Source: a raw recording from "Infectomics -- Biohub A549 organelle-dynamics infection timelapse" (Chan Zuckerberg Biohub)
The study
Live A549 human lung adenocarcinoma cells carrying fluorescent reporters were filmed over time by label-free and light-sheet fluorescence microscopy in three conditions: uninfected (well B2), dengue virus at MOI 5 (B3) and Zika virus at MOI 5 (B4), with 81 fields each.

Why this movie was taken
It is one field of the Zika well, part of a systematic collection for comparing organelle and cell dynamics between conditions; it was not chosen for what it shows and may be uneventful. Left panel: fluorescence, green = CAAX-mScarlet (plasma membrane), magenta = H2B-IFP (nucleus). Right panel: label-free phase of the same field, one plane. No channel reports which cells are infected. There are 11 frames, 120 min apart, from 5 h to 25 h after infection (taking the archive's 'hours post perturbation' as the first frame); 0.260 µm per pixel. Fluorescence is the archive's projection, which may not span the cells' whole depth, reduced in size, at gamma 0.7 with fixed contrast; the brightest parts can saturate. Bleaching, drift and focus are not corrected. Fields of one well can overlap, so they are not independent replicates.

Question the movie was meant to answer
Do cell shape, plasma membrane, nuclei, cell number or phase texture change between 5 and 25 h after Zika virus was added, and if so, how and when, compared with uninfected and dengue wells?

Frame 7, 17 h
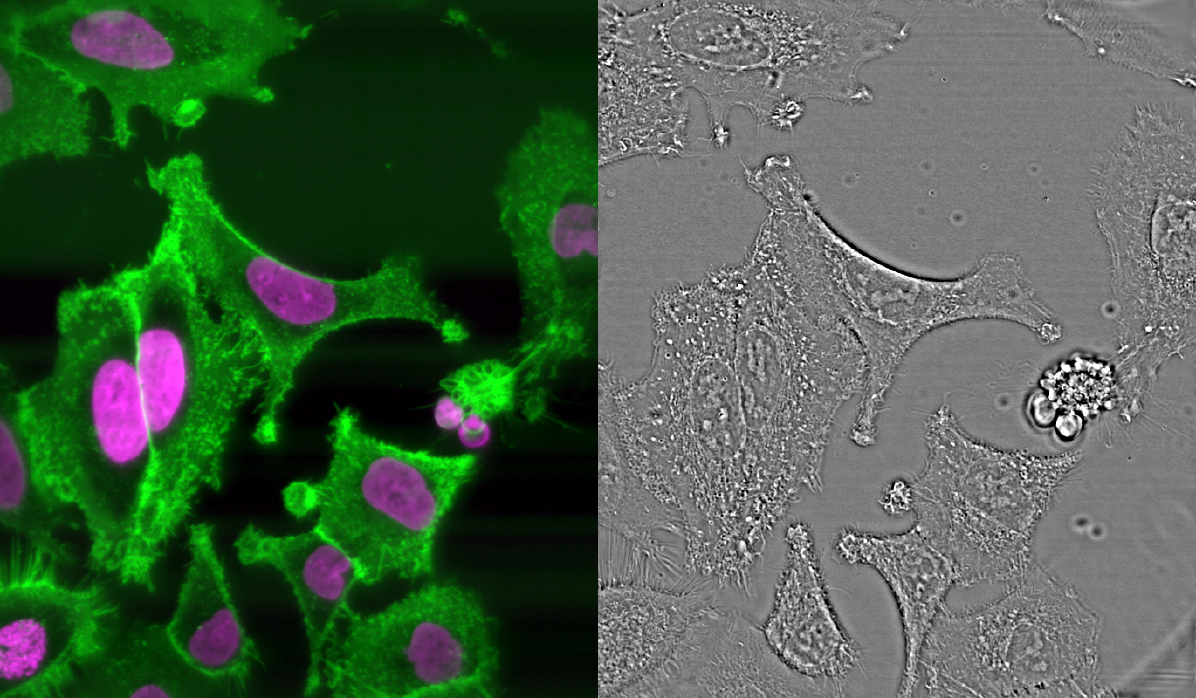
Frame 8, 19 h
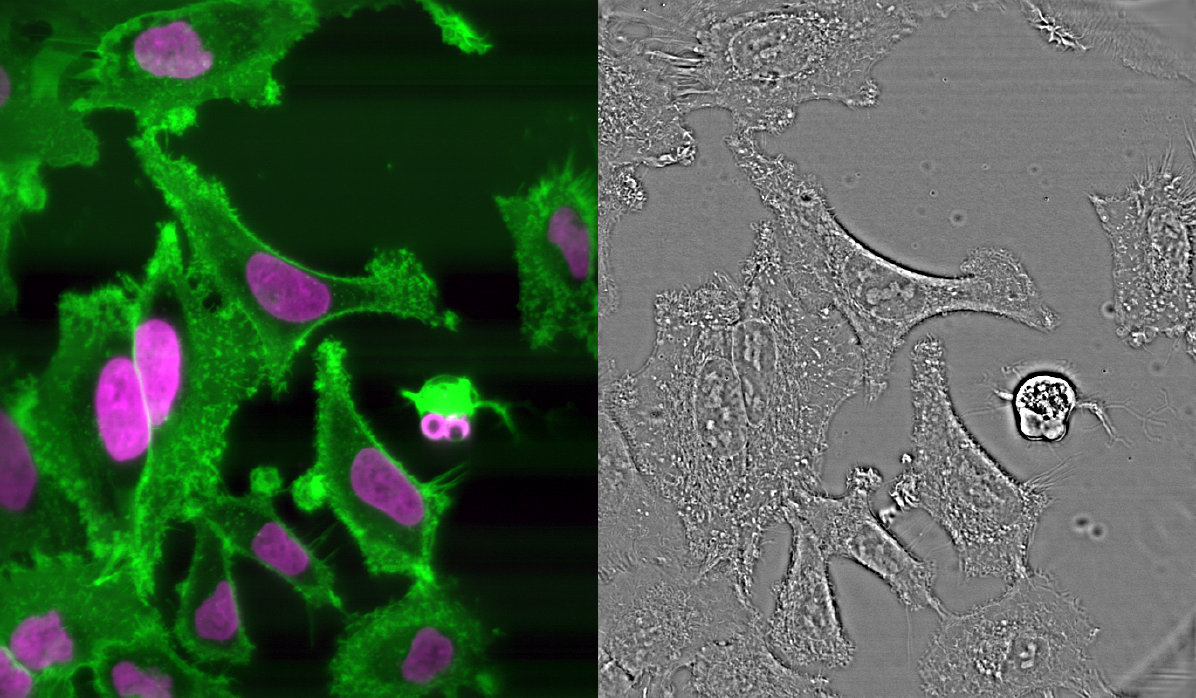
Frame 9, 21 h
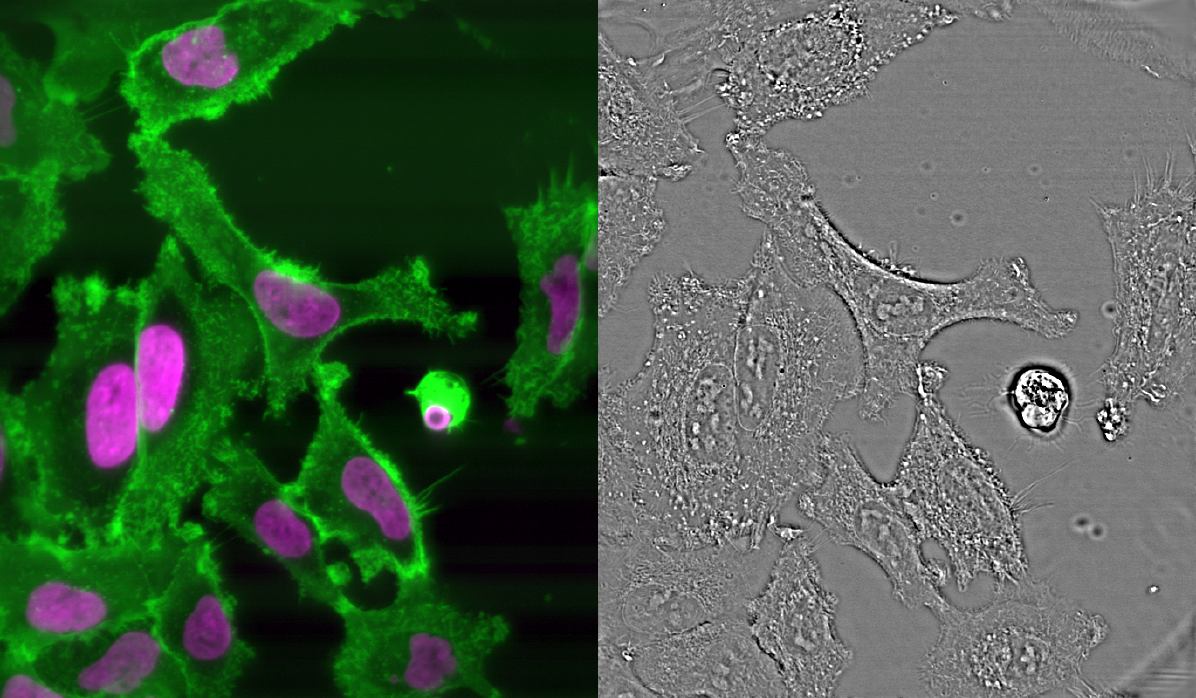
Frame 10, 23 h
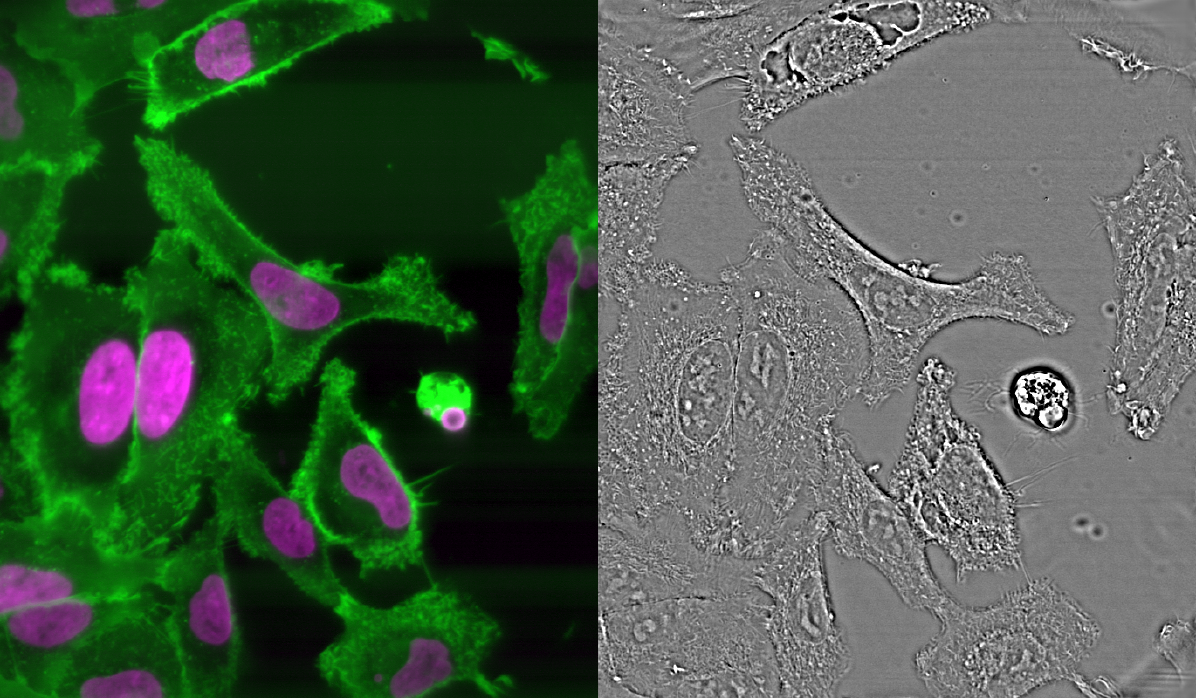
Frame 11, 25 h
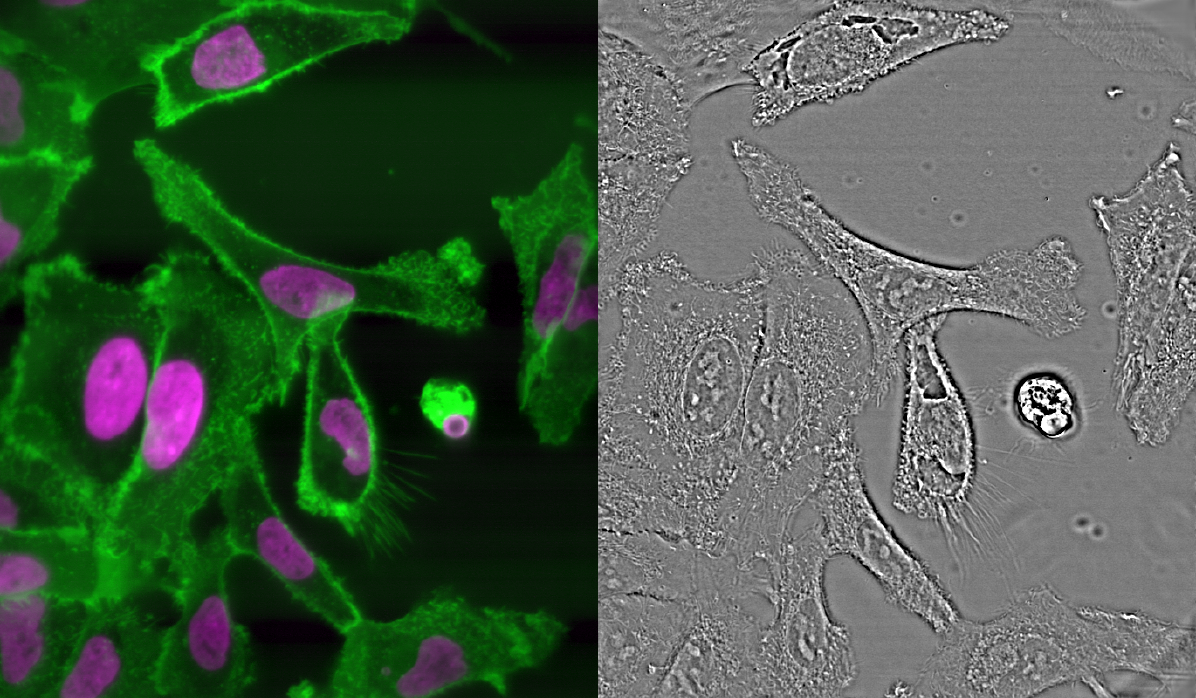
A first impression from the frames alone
Persistent nuclear indentation precedes large smooth-walled spaces in two separate cells. The uppermost nucleus is indented from 19 h and its large spaces appear by 23 h. The elongated cell's nucleus is bean-shaped from 21 h, with small spaces at 23 h and larger ones at 25 h, on the concave side. The same order in two cells suggests a perinuclear compartment presses on chromatin before phase can resolve it. Zika remodels ER beside the nucleus, so this is a candidate early sign. Infection is unmarked, and other ER or osmotic stress could do the same.

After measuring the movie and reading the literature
Two nuclei dent before large clear spaces appear
In two cells from a dish given Zika virus, the nucleus became dented two to four hours before large clear spaces were plain in the cell, but equally dented nuclei are common in uninfected cells, so the dent is not shown to be an early sign of infection.

The main test of specificity went against this finding. Nuclei with a dent of at least 1.3 µm in two consecutive frames make up 12 of 39 uninfected tracks, 10 of 31 Zika tracks and 5 of 16 dengue tracks. Whether dented nuclei go on to vacuolate more often than smooth ones was not tested cell by cell, and no channel identifies infection, ER or virus.

What is seen is narrower. Two cells in the main movie form large smooth-walled spaces, and both nuclei changed shape beforehand. The elongated cell's nucleus goes from 0.58 µm of concavity at 19 h to 1.66, 2.03 and 2.21 µm at 21, 23 and 25 h; its spaces are small at 23 h and large at 25 h. The upper nucleus is notched by 0.94 µm at 19 h and 1.66 µm at 21 h, but becomes a flat face by 25 h (0.37 µm); its large spaces are plain at 23 h. 'Persistent' therefore holds in one of two cells. Pockets beside the upper nucleus and rising phase texture at 21 h shorten the lead to about one frame.

The place of the spaces matters. Overlaying chromatin on phase shows granular material, visible to phase, in both concavities before the large spaces. In the upper cell the spaces open at both ends, one against the convex side. In the elongated cell one opens at the upper pole and the other reaches the lower lip of the concavity. This does not look like a single hidden vacuole pressing on the nucleus in the upper cell, but in the elongated cell that is not excluded.

Dents without spaces are easy to find: a small neighbour in the same movie, and in Zika movie 005004 a nucleus curling round a granular cluster over six hours. The same movie holds one edge-cut partial match, a horseshoe nucleus with a smooth rim space at 23 h. I saw no similar spaces at 19-25 h in two uninfected movies, by eye and not blind. The full sequence appears in 0 of 5 other movies.

Published Zika work describes perinuclear convergence of ER clusters and compact factories assumed to precede bloated-ER ones. What is left as new is an order of events in two cells. Cell narrowing over the same hours, normal organelle crowding, and nuclear tilt hidden by projection could each give it, and two-hour sampling blurs it. I judge the order real at this sampling, its cause unknown, and its use as an early Zika sign unlikely.

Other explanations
1. Zika replication compartment (clustered ER) dents the nucleus, then ER elsewhere swells: about 25%, evidence above.
2. Cell contraction alone bends the nucleus: about 30%, overlaps the best explanation. For: both cells narrow over the same frames. Against: the bend is one-sided, facing granular material.
3. Normal Golgi or centrosome-side organelle cluster in the dent: about 30%, overlaps. For: a 005004 nucleus becomes bean-shaped round a granular cluster over 19-25 h without large spaces; granular clusters beside nuclei also occur in uninfected cells. Against: none available without a marker.
4. The nascent space itself presses: about 10%. For: a space reaches the lower lip of the elongated cell's concavity at 25 h and pockets border the upper nucleus at 21 h. Against: the upper notch contains granules and its spaces lie at both ends.
5. Projection or threshold artefact: under 10%. A nucleus tilting or folding in depth can look notched in a projection, and this cannot be excluded. Against it as a whole: smooth change over three to four frames in the elongated cell while neighbours stay smooth.

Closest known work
Nearest opened: PMC8435300 (passages). Electron microscopy of Zika-infected glioblastoma cells: compact ER factories (type 1) and factories with bloated ER forming large vacuoles (type 2), assumed earlier and later. Same: compact region and large spaces. Differs: fixed cells, known infection; no nuclear denting in passages read. Left as new: only a dent-then-space order in two live cells of unknown infection status.
PMC10754076 (passages): live Zika ER clusters merge and converge beside the nucleus. No denting or vacuolation in returned passages.
PMC13517270 (passages): NS3 alone forms a structure like the replication compartment next to the nucleus; no match for indent, kidney, concav or deform.
PMC6971992 (review passages): ER-derived vacuoles and paraptosis-like death in Zika infection, citing Monel 2017, which I did not open.
PMC3447744 (not opened; abstract): kidney-shaped nucleus round a cytomegalovirus compartment; same geometry, unrelated virus.

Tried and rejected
Excess denting in Zika: not found. Fraction of nuclei deeper than 1.3 µm at 19-25 h: Zika 0.24, 0.30, 0.45; uninfected 0.27, 0.25; dengue 0.26. Persistent dents at least 0.9 µm: Zika 3/7, 2/12, 7/12; uninfected 8/16, 11/23; dengue 6/16. New onset from a smooth nucleus: Zika 2/7, 0/12, 2/12; uninfected 0/16, 3/23; dengue 4/16. Caveats: segmentation can merge touching nuclei or clip lobes, tracks were linked by nearest neighbour at two-hour intervals, and the main movie's onset tracks were not matched to named cells.
Ring phase SD as a vacuole score: rejected, because cell edges raise it in cells without spaces.
Early report claim that the granular domain is space-free in both cells and probably shapes both nuclei: narrowed, because the elongated cell's lower space reaches its concavity at 25 h and the filling of control dents was not examined.

